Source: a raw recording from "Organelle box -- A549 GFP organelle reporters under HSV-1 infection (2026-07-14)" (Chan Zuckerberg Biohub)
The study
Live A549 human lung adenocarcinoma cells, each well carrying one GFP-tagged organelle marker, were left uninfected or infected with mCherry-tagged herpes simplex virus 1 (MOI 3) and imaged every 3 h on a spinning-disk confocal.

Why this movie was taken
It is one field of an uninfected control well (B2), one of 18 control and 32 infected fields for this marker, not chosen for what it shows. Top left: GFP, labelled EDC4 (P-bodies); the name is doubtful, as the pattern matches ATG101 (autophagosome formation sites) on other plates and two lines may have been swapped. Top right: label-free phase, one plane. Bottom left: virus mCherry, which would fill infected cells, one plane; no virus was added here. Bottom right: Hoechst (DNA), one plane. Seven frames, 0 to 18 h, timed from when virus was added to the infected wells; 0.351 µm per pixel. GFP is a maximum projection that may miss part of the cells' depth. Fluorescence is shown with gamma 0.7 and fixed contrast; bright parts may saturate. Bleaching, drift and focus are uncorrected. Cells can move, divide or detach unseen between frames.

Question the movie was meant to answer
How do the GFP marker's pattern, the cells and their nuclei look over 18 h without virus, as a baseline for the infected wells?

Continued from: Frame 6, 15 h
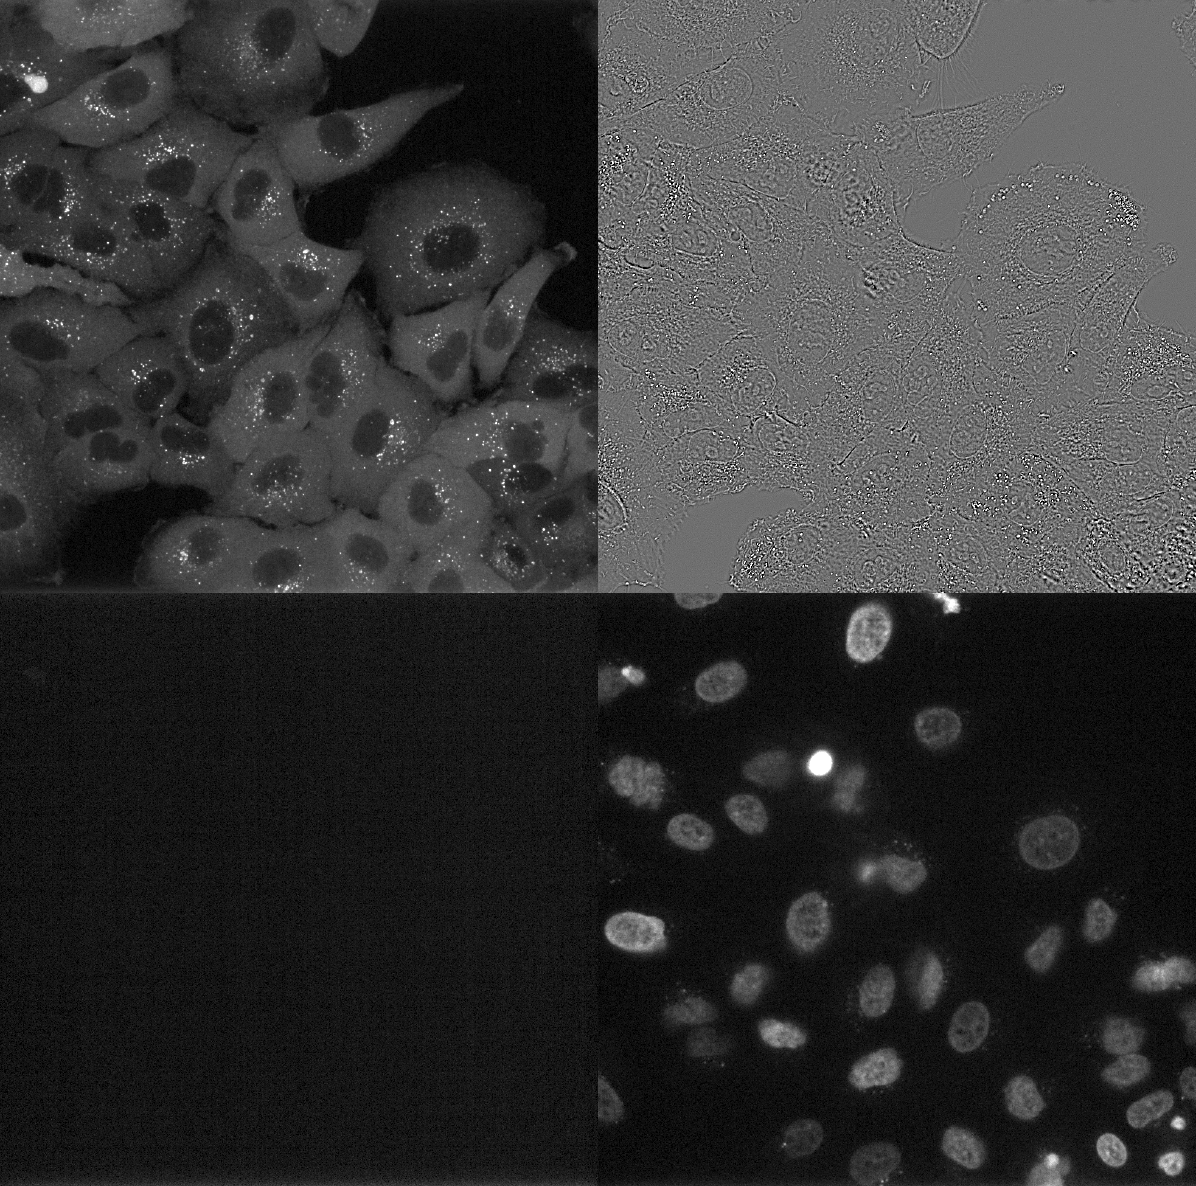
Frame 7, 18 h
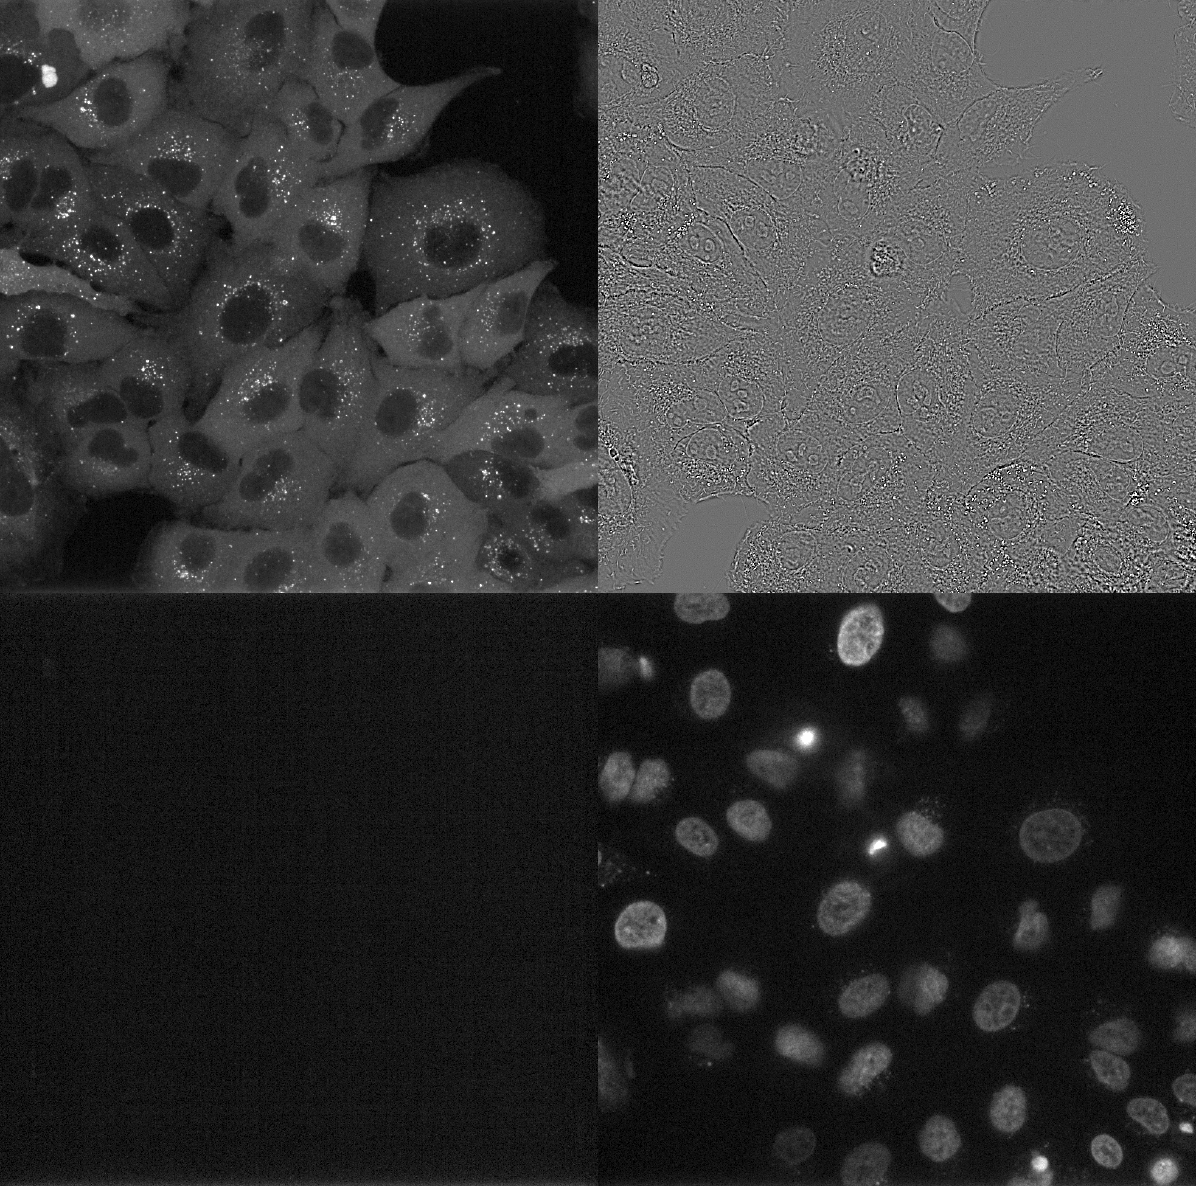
The cells finish the series still dividing and closing gaps. The mitotic cell at the upper edge has given way to two interphase nuclei. The daughter lying fully in view has flattened and carries a cluster of brighter puncta beside its nucleus, consistent with assemblies growing back after mitosis, although much of its mother was out of view. The tapered cell below it probably divided entirely between frames: its one nucleus is now two smaller, dimmer ones, both cells carry puncta, and one keeps the pointed process. No mitotic plate is visible now.

At the left, the two nuclei formerly pressed together have rounded apart, with the seam between them still visible and a puncta cluster on each outer side, as expected of respreading daughters. The elongated daughter beside the circular cell has broadened and shortened its process, as cells often do on respreading.

The corpses persist and shift with the cells beneath, so they are probably attached. The blurred body near one nucleus is sharper, perhaps only from focus. Over 18 h, detected puncta stayed near 1,000 in the field while the visible nuclei rose from about 25 to 42. Puncta per cell therefore drifted down, probably because divisions outpaced new assembly, with some bleaching. Living cells stayed mCherry-negative, leaving a baseline of proliferation, some death and occasional misshapen nuclei.

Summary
These uninfected A549 cells divide, crawl and close gaps while a GFP-tagged protein is shared between soluble cytoplasm and puncta. The puncta are P-bodies if it is EDC4, or autophagosome initiation sites if ATG101. Visible nuclei rose from about 25 at 0 h to about 42 at 18 h; some 15 probable divisions account for most of this.

Mitotic cells appeared at 0, 3, 6, 9, 12 and 15 h, usually replaced three hours later by two interphase nuclei in puncta-bearing cells. In the four mitotic cells that could be compared in full with three hours earlier (6, 9 and two at 12 h), bright puncta fell by about half or more while many small ones stayed. Interphase cells mostly kept dozens, often on one side of the nucleus.

The isolated spiky cell spread by 9 h into a broad, circular lamella joined to its neighbours, probably actin-driven. Condensed DNA bodies marked low-level death throughout. Living cells showed no detectable virus mCherry.

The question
Largely answered for this field. Living cells remain mostly flat and cohesive, with oval, GFP-poor nuclei and many cytoplasmic puncta. Detected puncta held near 1,000 while cells multiplied, so their density fell by about a third, or a quarter after allowing for the dimming GFP pool. Two other control fields, one from another well, fell similarly, so a modest decline in puncta per cell is not evidence of infection. Neither are division, crowding, pyknotic bodies or lobed, accessory and paired nuclei, present from 0 h. In one infected field, mCherry filled many cells by 12 h and Hoechst formed nuclear rims; neither appears here.

The movie cannot identify the marker. Bleaching and cell spreading may contribute to the decline, and three-hour gaps hide mitosis and turnover: puncta of ATG13, ATG101's partner, last only about 3 min (PMC7138195). The remaining control fields are needed for a range.

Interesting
1. Puncta may partly disassemble in mitosis and re-form afterwards, as reported for P-bodies (PMC3534667) and autophagy initiation (PMC7138195). Moderately sure of the dimming: the 0 and 6 h cells still held about 50 puncta, and rounding shifts puncta out of the imaged depth. Image full stacks every minute, with DDX6 and ATG13 antibodies to settle identity.

2. At the left island's edge, one nucleus at 6 h became two flattened nuclei at 9 h, later lobed. A line in phase separates them from 9 h on, so they are probably two daughters with misshapen nuclei, perhaps after uneven segregation. Yet the cell with an accessory nucleus gave two smooth nuclei at 15 h. Low confidence in the cause; test with membrane and lamin markers.

3. Some DNA-bright corpses shift with living cells, and a vesicular body sits over one cell beside its nucleus at 18 h. The cells might be engulfing dead neighbours, which could carry DNA or GFP into survivors. Low confidence, since attachment looks alike. Use a pH-sensitive corpse dye, z-stacks and phagocytosis inhibitors.

